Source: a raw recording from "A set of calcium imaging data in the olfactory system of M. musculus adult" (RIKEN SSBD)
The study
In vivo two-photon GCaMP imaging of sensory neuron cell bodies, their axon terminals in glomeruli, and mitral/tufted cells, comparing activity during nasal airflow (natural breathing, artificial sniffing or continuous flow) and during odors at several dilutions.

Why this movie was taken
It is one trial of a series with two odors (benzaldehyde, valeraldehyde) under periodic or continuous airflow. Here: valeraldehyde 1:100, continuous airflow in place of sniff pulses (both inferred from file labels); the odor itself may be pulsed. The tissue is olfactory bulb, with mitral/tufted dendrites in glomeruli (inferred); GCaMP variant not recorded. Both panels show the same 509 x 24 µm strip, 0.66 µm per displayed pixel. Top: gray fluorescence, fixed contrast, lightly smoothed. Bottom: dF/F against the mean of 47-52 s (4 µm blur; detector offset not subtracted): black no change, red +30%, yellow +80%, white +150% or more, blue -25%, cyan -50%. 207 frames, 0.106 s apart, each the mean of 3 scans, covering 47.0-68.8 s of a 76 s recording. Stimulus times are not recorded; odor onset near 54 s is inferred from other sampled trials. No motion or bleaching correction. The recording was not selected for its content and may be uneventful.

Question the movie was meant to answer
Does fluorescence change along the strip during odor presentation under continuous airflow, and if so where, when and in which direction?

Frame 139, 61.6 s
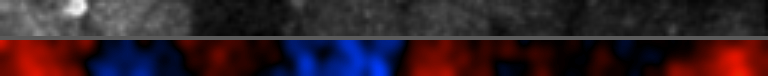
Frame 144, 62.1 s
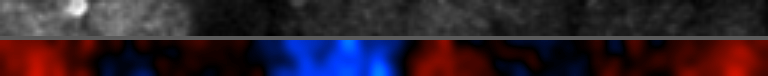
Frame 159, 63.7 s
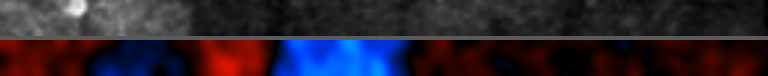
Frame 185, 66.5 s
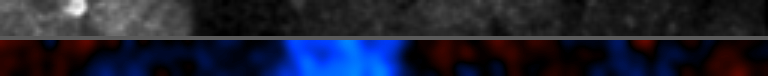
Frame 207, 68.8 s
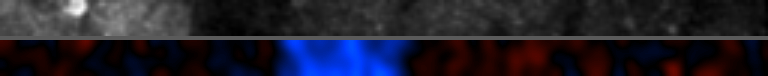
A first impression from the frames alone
The strongest responder is silenced for more than seven seconds after its odor response, while its neighbours burst. Seen: this glomerulus sheds its excitation in about half a second, then sinks to 20-30% below its pre-odor mean from about 62 s to the last frame. Its pre-odor lows were only 8-10% below and brief. Its borders stay fixed, and the dim and far glomeruli resume bouts of 10-20%, which argues against strip-wide bleaching or focus loss. The depth means its pre-odor baseline contained substantial tonic fluorescence that the response abolished. Inference: lasting periglomerular inhibition, hyperpolarization after excitation, adapted sensory neurons that no longer follow the airflow, or faster calcium extrusion holding resting calcium low. The partial lift near 68 s suggests recovery over tens of seconds at most.

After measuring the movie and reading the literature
A strong odor leaves one glomerulus briefly airflow-silent
In all three valeraldehyde trials examined, from what appears to be one mouse, the glomerulus that valeraldehyde excited most lost much of its resting calcium signal for several seconds afterwards, and in the single trial with pulsed air it also nearly stopped following the pulses; the cause was not tested.

Glomeruli can carry activity without odor, partly driven by air moving through the nose (PMC13116878). Does the glomerulus most excited by valeraldehyde really lose this background afterwards?

Yes, in 3 of 3 valeraldehyde movies and 0 of 3 benzaldehyde movies, apparently all from one strip of one animal. What is missing comes first: no sensory input was imaged, nothing was blocked, concentration was not varied, and only one valeraldehyde trial had pulsed air. The cause is untested.

In movie 69 the signal sinks 20-30% below its pre-odor mean, about 55% if the display black is taken as zero, with its floor near 65.4 s and partial recovery by the end. Its fluctuations shrink about eightfold while a neighbour of similar brightness keeps its own. The whole width falls together, no pixel is clipped at black, and the un-normalised gray panel shows it too, so averaging, blur or the choice of baseline did not make it. The excerpt ends before full recovery.

With pulsed air (movie 70) this glomerulus follows each pulse before odor. Afterwards its following is 0.12, 0.17, 0.46 and 0.74 of normal in successive windows, while two neighbours keep at least 0.80. The air still pulsed, but this glomerulus barely responded.

The effect depends on the odor. Benzaldehyde also excites this glomerulus, yet in continuous air its signal then rises. In the one periodic benzaldehyde movie two other regions nearly lose following and regain it. In all, near-loss occurs in 3 of 14 region-odor pairs. It is not fully selective: two more regions end that trial with about a third of their following.

I favour adaptation of the sensory neurons, at about 45%. All three near-loss pairs had responses that decayed during the odor. But three other excited pairs decayed without near-loss, and two that barely decayed lost following later. Inhibition in the bulb (about 30%) or a change in the mitral/tufted cells (about 15%) could also explain it.

The first reader was right about the dip and its rough duration, and named loss of airflow following among the options. 'Bursting neighbours' does not hold for the dim glomerulus in the replicate.

The nearest paper opened, PMC13066794, already shows odor-specific suppression of odor-excited mitral/tufted glomeruli lasting seconds. Possibly new is the brief loss of airflow following. The likely source paper could not be read and may show it. I score this as a new case of a known kind.

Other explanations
1. Lasting bulbar inhibition or cortical feedback, about 30%. For: published OFF suppression in M/T glomeruli is attributed mainly to the bulb (PMC13066794); the delayed fall of following in E-benzaldehyde is not what simple adaptation recovery predicts. Against: D is silenced while E and B are little changed after valeraldehyde. 
2. M/T hyperpolarization or raised threshold after excitation, about 15%. For: D-valeraldehyde has the largest gray rise (0.397). Against: F-benzaldehyde loses following after a rise of 0.069, whereas E-benzaldehyde, rise 0.378, keeps it at first. 
3. Faster calcium extrusion with unchanged spiking, about 3%. Against: loss of pulse following and of fluctuations. 
4. Imaging or processing artefact, about 3%. Averaging 3 scans (0.106 s) and the 4 µm blur cannot make a seconds-long drop limited to one glomerulus and one odor; the un-normalised gray panel shows it, so the dF/F baseline does not create it; no black clipping, shift at most 0.2 px in 69. The strip is thin and unregistered in depth, but B and E stay in place and return to within a few percent. The excerpt ends at 68.8 s, so full recovery is unseen. 
5. Airflow stopped after odor, about 2%. Against: E and B in movie 70. 
6. An unusually high pre-odor baseline, about 2%. Against: the floor is below every pre-odor frame in 69.

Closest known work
Nearest: PMC13066794 (opened). Same: mouse M/T-dendrite GCaMP6f in glomeruli, 5 s odors, ON-responding glomeruli suppressed for seconds after odor, odor-specific pattern. Left as possibly new: loss of following of plain pulsed air in an odor-dependent glomerulus, seen here in single periodic trials; the passages read do not treat controlled airflow. 
PMC13116878 (opened in part): airflow and sensory-neuron spiking sustain basal glomerular activity; no post-odor silencing in the passages read. 
PMC4585128 (opened in part): 30 s odor reduces later odor responses for minutes, attributed to sensory adaptation; tests odor responses, not airflow following. 
PMC8059884 (opened in part): M/T calcium suppression usually goes with lower glutamate input; scored from odor onset to 0.5 s after offset. 
PMC8474650 (abstract only): tests whether the bulb, beyond the periphery, contributes to adaptation, and its title says it does; counts against a purely peripheral account. 
Iwata 2017: not available.

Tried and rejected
Rejected for movie 69: brightness-dependent bleaching, lateral shift, repeated frames, black clipping. Left-side pattern correlation is only 0.72-0.77 in the benzaldehyde movies, with a 0.5 px shift in 66; B itself changes there, so motion is not cleanly excluded for B. 
Rejected: 'neighbours burst' as an effect of the silencing. 
Rejected: 'silencing scales with the preceding excitation'. 
Weakened by the added test: my first rule that saturating, decaying responses predict silence; also that the spared benzaldehyde glomeruli keep their airflow following: E and A lose about two thirds of it. 
B's dip during valeraldehyde is separate and ends with the odor. All ten literature searches used; none returned a paper showing loss of airflow following after odor.

